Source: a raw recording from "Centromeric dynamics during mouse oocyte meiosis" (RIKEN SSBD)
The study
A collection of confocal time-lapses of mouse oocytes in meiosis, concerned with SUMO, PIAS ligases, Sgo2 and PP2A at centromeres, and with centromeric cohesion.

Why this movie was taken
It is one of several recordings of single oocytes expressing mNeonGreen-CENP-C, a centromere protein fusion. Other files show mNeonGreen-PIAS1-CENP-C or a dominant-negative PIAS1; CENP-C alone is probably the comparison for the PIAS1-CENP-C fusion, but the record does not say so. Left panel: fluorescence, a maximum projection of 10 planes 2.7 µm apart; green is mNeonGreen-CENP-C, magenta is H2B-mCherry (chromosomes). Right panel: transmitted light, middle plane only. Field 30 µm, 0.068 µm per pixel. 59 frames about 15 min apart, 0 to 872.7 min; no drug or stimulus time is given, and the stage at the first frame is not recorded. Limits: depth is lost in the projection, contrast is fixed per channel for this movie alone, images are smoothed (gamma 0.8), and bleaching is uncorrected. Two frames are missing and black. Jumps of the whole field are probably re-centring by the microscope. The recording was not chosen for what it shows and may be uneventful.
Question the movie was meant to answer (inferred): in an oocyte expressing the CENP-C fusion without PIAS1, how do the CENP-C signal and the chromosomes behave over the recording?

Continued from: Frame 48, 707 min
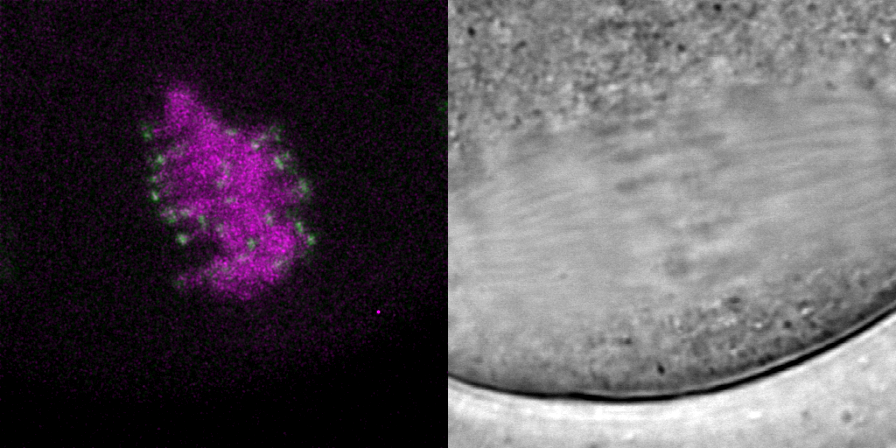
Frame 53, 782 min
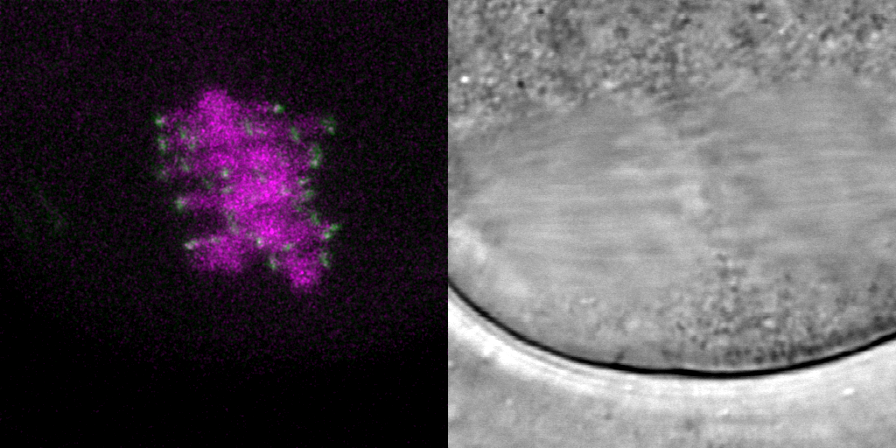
The oocyte is still in metaphase I, with its homologues joined and no coordinated anaphase about 12 h after breakdown. CENP-C still lines both poleward faces, the rows roughly 10 µm apart, while H2B stays brightest between them, as expected if chiasmata and intact arm cohesion resist kinetochore pulling.

The least settled bivalents lie at the cortical end of the plate. There, one body reached poleward with CENP-C at its tip at 767 min, and two H2B lobes now sit about 6 µm apart on opposite sides. They are probably two bivalents displaced in opposite directions; early separation of one homologous pair is possible but unproven.

Spindle fibres and nearby cortex turned together by roughly 10–20°, mostly in the last 15 minutes, so whole-oocyte rotation has resumed. The visible pole cloud is now an elongated band across the end of the fibres, fitting the broad poles of acentriolar mouse spindles. It lies about 5–6 µm from the cortex, perhaps 1–2 µm closer than before, although the plate is scarcely nearer. No polar body is visible.

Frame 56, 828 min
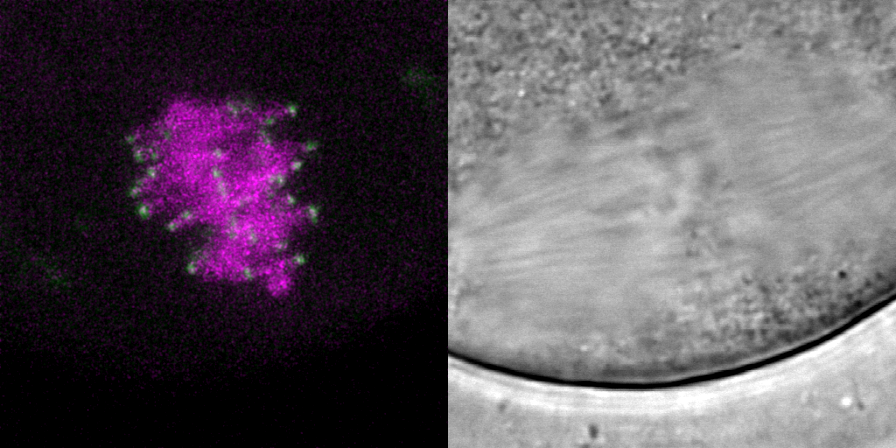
The oocyte remains in metaphase I almost 13 h after nuclear envelope breakdown: its homologues are still joined, and small bivalent movements continue without coordinated anaphase. CENP-C still marks both poleward faces, with rows about 10–11 µm apart, and H2B fills the space between them. Kinetochore pulling is therefore probably still opposed by chiasmata and arm cohesion.

The two displaced bodies at the cortical end of the plate came closer by 813 min, and the more isolated one has now merged into the main mass. This reversal favours excursions by two bivalents over early separation of one homologous pair. Another CENP-C-tipped end reached poleward at 797 min and has since drawn back.

Spindle fibres and nearby cortex have turned back together by about 10°, undoing most of the turn made by 782 min, so the whole oocyte probably rocks in place rather than rotating steadily. Both pole clouds are now in view, about 28 µm apart, short of the earlier 32 µm, through spindle shortening or tilt. Neither plate nor visible pole has come clearly nearer the cortex, so the slight approach suggested at 782 min has not continued.

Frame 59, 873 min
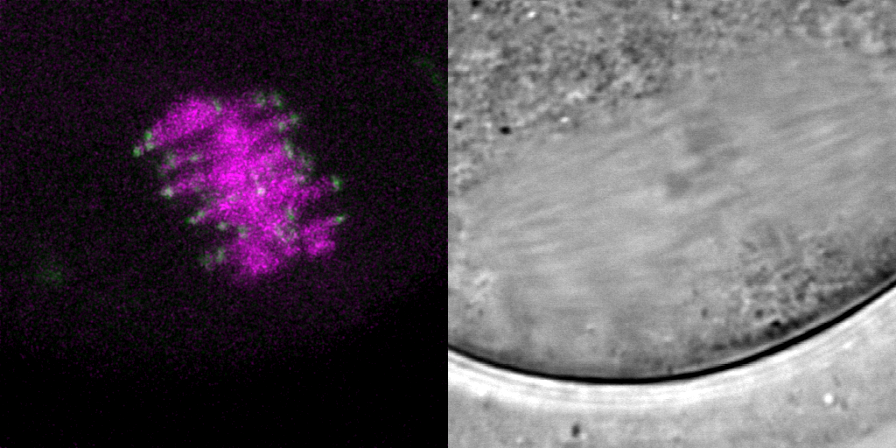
The oocyte ends the recording still in metaphase I, about 13.5 h after nuclear envelope breakdown, with no coordinated homologue separation or visible polar body. Its bivalents lie more clearly parallel, as tapered H2B extensions tipped with CENP-C. The poleward rows remain about 9–10 µm apart and H2B is densest between them, consistent with chiasmata and arm cohesion still resisting kinetochore pulling.

Several tips carry doublets of CENP-C foci about 0.7–1.1 µm apart. These may be resolved sister kinetochores, but adjacent bivalents overlapping in projection could look the same.

At the cortical end, an H2B body has separated from the mass by a narrow gap since 858 min, its CENP-C focus facing the pole; another excursion is more likely than anaphase. The pole clouds stay about 28–29 µm apart and the plate about 12–13 µm from the cortex. Sustained checkpoint signalling or low APC/C activity could explain the hold, but neither is measured. The fusion is an unlikely sole cause, because other oocytes expressing the same CENP-C fusion divide much sooner.

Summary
A mouse oocyte leaves prophase arrest by condensing its chromosomes and building a spindle that pulls homologous centromeres toward opposite poles. Chiasmata and arm cohesion normally resist that pull until separase acts.

At 0 min this oocyte had an intact nucleus, with clustered CENP-C foci mostly around the large nucleolus. Between 45 and 60 min the nucleolus disassembled, chromatin condensed and the nucleus lost its unbound fusion proteins, so the envelope had become leaky, although rim fragments lasted to about 166 min. Individual bivalents resolved by 90 min, then reoriented without congressing until about 196–211 min, when they began to share an axis. They spread again at 226–241 min, as probable poles appeared at the two ends of that axis.

Most were bioriented by 271 min, and two stragglers left the polar regions by 286 min. Between 391 and 512 min the probable spindle turned and came to lie alongside the cortex. The plate tightened from about 14 to 10–11 µm by 587 min. Homologues then stayed together through 873 min, despite individual excursions, with no coordinated anaphase or visible polar body.

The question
The movie answers this partly. CENP-C stayed on centromeres throughout: about a dozen clustered foci at 0 min dispersed into smaller foci at bivalent ends (135 min), then lined both poleward faces (587 and 873 min). It also coated the arms at first and left them over about four hours. Chromosomes aligned along an axis (211 min) and formed a metaphase I plate, so this CENP-C-expressing oocyte can build bipolar attachments, but it did not divide within about 13.5 h of breakdown. That hold is not typical of the fusion. In the same-day CENP-C recording L19, already at breakdown at 0 min, a polar body was visible by 451 min. In L3 two chromosome groups were apart by 441 min, and in L7 by 381 min. A PIAS1-CENP-C oocyte (L2) separated homologues at about 421 min, so this movie alone is a poor baseline for division timing. No uninjected control was seen. Bleaching and projection limit absolute CENP-C amounts, and centromeric cohesion was not tested.

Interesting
1. This oocyte held metaphase I while three others with the same fusion divided. The hold is clear, its cause unknown. Persistent checkpoint signalling, low APC/C activity or poor oocyte quality could explain it; the fusion or imaging alone is less likely. Oocytes without a surrounded nucleolus extrude polar bodies less often (PMC8082495), but the weak H2B shell here does not settle the configuration. Test with Mad2 staining, securin or cyclin B1 reporters and an Mps1 inhibitor, after sorting oocytes by DNA staining.

2. CENP-C left the chromosome arms but not the centromeres. Relative to H2B, arm signal fell from about 0.8 at 105 min to 0.2 at 271 min, while foci stayed bright, and L19 shows a similar fall. Uniform bleaching or bleed-through would not do this (fairly confident). Loosely bound excess fusion may exchange into the cytoplasm or be displaced as chromosomes mature. Test with photobleaching recovery, lower mRNA doses and endogenous CENP-C staining.

3. Faint CENP-C-channel clouds lay off the ends of the spindle axis, clearest from about 241 min and compact from 286 min, and later turned with the bivalents. They are probably pole-associated (fairly confident), but could be fusion protein or autofluorescent material gathered there. Test with uninjected oocytes, mNeonGreen alone, pericentrin or CEP192 markers and endogenous CENP-C staining.

